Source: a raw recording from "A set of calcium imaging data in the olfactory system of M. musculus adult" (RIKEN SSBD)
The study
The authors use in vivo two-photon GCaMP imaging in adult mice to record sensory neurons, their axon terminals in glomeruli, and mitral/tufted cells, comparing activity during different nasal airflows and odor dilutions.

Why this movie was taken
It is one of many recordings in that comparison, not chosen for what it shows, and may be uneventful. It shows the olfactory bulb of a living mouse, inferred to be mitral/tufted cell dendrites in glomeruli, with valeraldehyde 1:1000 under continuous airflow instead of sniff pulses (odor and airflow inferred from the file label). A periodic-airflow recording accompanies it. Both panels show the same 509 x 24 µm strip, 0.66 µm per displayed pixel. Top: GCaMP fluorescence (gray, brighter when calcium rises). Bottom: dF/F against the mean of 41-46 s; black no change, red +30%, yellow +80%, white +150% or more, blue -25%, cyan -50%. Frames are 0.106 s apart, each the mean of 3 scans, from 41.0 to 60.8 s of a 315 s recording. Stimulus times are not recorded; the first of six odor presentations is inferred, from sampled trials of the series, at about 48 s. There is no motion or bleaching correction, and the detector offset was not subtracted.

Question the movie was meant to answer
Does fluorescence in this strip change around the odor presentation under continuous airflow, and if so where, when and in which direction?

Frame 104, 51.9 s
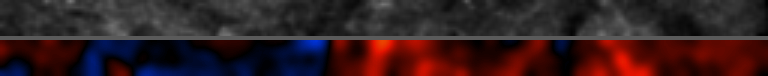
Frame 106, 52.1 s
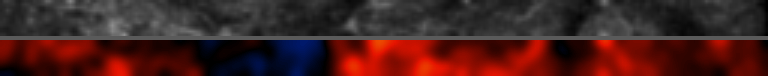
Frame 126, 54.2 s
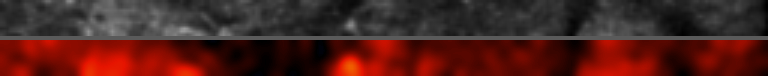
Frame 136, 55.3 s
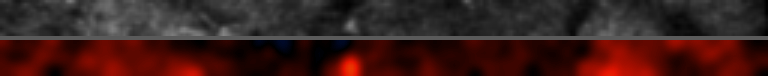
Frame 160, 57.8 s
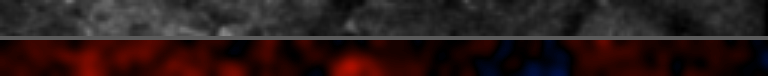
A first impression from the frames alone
Compact process is re-excited in repeated pulses and outlasts its own glomerulus. Seen: after reaching rest near 51.2 s, the process climbs to nearly +80% at 52.7-52.9 s. It then weakens and recovers several times: lower at 53.4 s, high near 53.8-53.9 s, lower at 54.2 s, high at 54.6 s, lower at 55.3 s, high again at 55.6 s. The peaks are therefore about 0.8-1.0 s apart. At 55.6 s the adjacent middle tufts are only weakly raised, so the process no longer simply follows them; a smaller pulse comes near 57.8 s. Established: external tufted cells can burst intrinsically and rhythmically. Inference: this could be one tufted cell or thick dendrite pushed into slow bursting after odor, with no sniff pulses pacing it. Breathing-locked focus shifts could mimic pulses in so small an object, and its outline does fade in some dips.

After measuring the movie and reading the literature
Bright process pulses in step with its glomerulus
In one trial, a small bright spot beside a smell-processing unit of the mouse brain lit up again after an odor and stayed active about a second longer than every patch of the neighbouring unit, but all six of its pulses came together with pulses of that unit, so it does not clearly keep its own beat.

What cannot be tested comes first. There is no breathing trace, no calcium-insensitive channel, and only one of six odor presentations, so cause and cell type stay open and everything below describes one process in one trial.

After the odor response collapses under steady airflow, the middle glomerular group and a small bright process at its edge become active again. The first reader proposed that the process pulses on its own and outlasts its glomerulus. The outlasting holds; the independence does not.

The process climbs from below baseline near 51.4 s to about three times baseline at 52.9 s, and reaches half its peak at 56.05 s. None of 39 equal boxes across the middle group decays as late (54.5-55.3 s) or keeps as much late signal. Slower clearance and continued firing cannot be separated, although renewed rises at 55.5 and 57.6 s favor firing (inference).

The process peaks six times, and 6 of 6 peaks fall within one frame of peaks in the adjacent tufts and in the middle group. Thirty-six of 39 middle-group boxes covary with it, including 19 of 21 at 66 µm or more, against 0 of 30 boxes in the left and right glomeruli. The clearest beat, 0.95 s, belongs to the middle group. In the process alone it is only suggestive (p about 0.06), and it vanishes once the tufts are regressed out (p about 0.6).

Several results narrow this. Eleven of 15 boxes in the weakly responding stretch also covary, so the events are not private to the middle group. With side tissue subtracted, the coupling of the process is marginal (r 0.37, null 0.34). The rhythm is weaker in the second half (p 0.05-0.14). One tuft event, at 56.48 s, skips the process, and the 57.64 s pulse is disproportionately large in it.

Could processing create it? Averaging three scans and light smoothing blur events but cannot make two glomerular regions covary and others not. A heartbeat aliased by 0.106 s sampling should affect all structures. Fixed-baseline dF/F does exaggerate contrast with the periodic movie, where the baseline of the process is twice as high and the absolute late rise is similar (0.121 against 0.135). Focus shifts are unlikely. Breathing remains possible, although pulsed air drives the middle, left and right glomeruli together and here they are uncoupled.

The nearest paper opened, PMC6597857, already reports output neurons outlasting their input after single inhalations. What is left is shared pulsing near 1 Hz without imposed sniffs, to be checked in the other five presentations.

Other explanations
1. Cell-autonomous slow bursting of one tufted cell (first reader): about 17%. For: brightest, outlasts 39 of 39 boxes, and the 57.64 s pulse is disproportionate. Against: 6 of 6 peaks are shared and no own rhythm remains after regression (p 0.55-0.60). One cell driving the glomerulus is not excluded. Deciding test, patch recording, cannot be run here.

2. Residual breathing or airflow fluctuation: about 10%. For: about 1 Hz is plausible for an anesthetized animal (state not recorded). Against: with pulsed air the middle, left and right glomeruli follow at lag 0 (r 0.98), whereas here they are uncoupled; no rhythm is found in the middle group before odor (p 0.53-0.68). No breathing trace exists, so it stays open.

3. Focus, motion or heartbeat aliased by 0.106 s sampling: about 7%. Against: no relation to displacement or spot width; 0 of 30 boxes in the left and right glomeruli covary. Axial motion is tested only indirectly.

4. Spill from tufts into the process or the reverse as the whole cause: about 4%. Against: coupling persists at 66 µm or more.

5. Noise: about 2%. Against: coincidence across separate ROIs.

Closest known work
Nearest opened: PMC6597857 (passages read). Artificial inhalation and two-photon imaging of mouse bulb cell types. Same: diverse response durations among output neurons, some outlasting sensory input, with intrinsic properties or external tufted drive proposed. Differs: locked to single inhalations; no continuous flow and no post-odor pulses in the passages read. Left as new: shared pulses near 1 Hz without imposed sniffing, in one trial.

PMC3578271 (passages read): OFF responses in juxtaglomerular neurons, most responders within 20 µm of their glomerulus. Differs: no slow pulses in the passages read. It cites Hayar et al. 2004, whose title states that external tufted cells burst intrinsically at theta frequency and are entrained by input; that paper could not be opened.

PMC12044044 (passages read): superficial tufted cells evoke bursts of about 1.5 s in mitral cells. Differs: slices, single stimuli.

PMC3610170 (passages read): mitral/tufted GCaMP follows sniffs, and sniff bursts can mimic offset responses. A caution here.

PMC5890244 (passages read; sister-cell diversity from the abstract): temporally diverse sister cells; first sniff only.

PMC13116878 (abstract only): stable glomerulus-specific basal activity. PMC7244196 (abstract only): synchronized ensembles in the accessory bulb, at infra-slow rates.

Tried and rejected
- Gaussian detrend before odor let the odor rise leak in and inflated correlations; replaced by within-window polynomials.
- Own rhythm in the process: not significant by periodogram or autocorrelation, nor after subtracting side tissue.
- Motion, centroid, width: no relation.
- Middle-group rhythm in halves: first half p 0.011-0.017; second half p 0.049-0.14, weaker. The 0.64-1.27 s band was chosen around the reader's estimate, so these p values are somewhat optimistic.
- Positive control: the same autocorrelation test finds the imposed periodic rhythm (0.84, p <0.001).
- A glomerulus-private rhythm, claimed in my first draft, is narrowed because the weak stretch also covaries (11 of 15 boxes).
- Possible anti-phase rhythm in the left glomerulus: its rhythm is not significant (p 0.15).

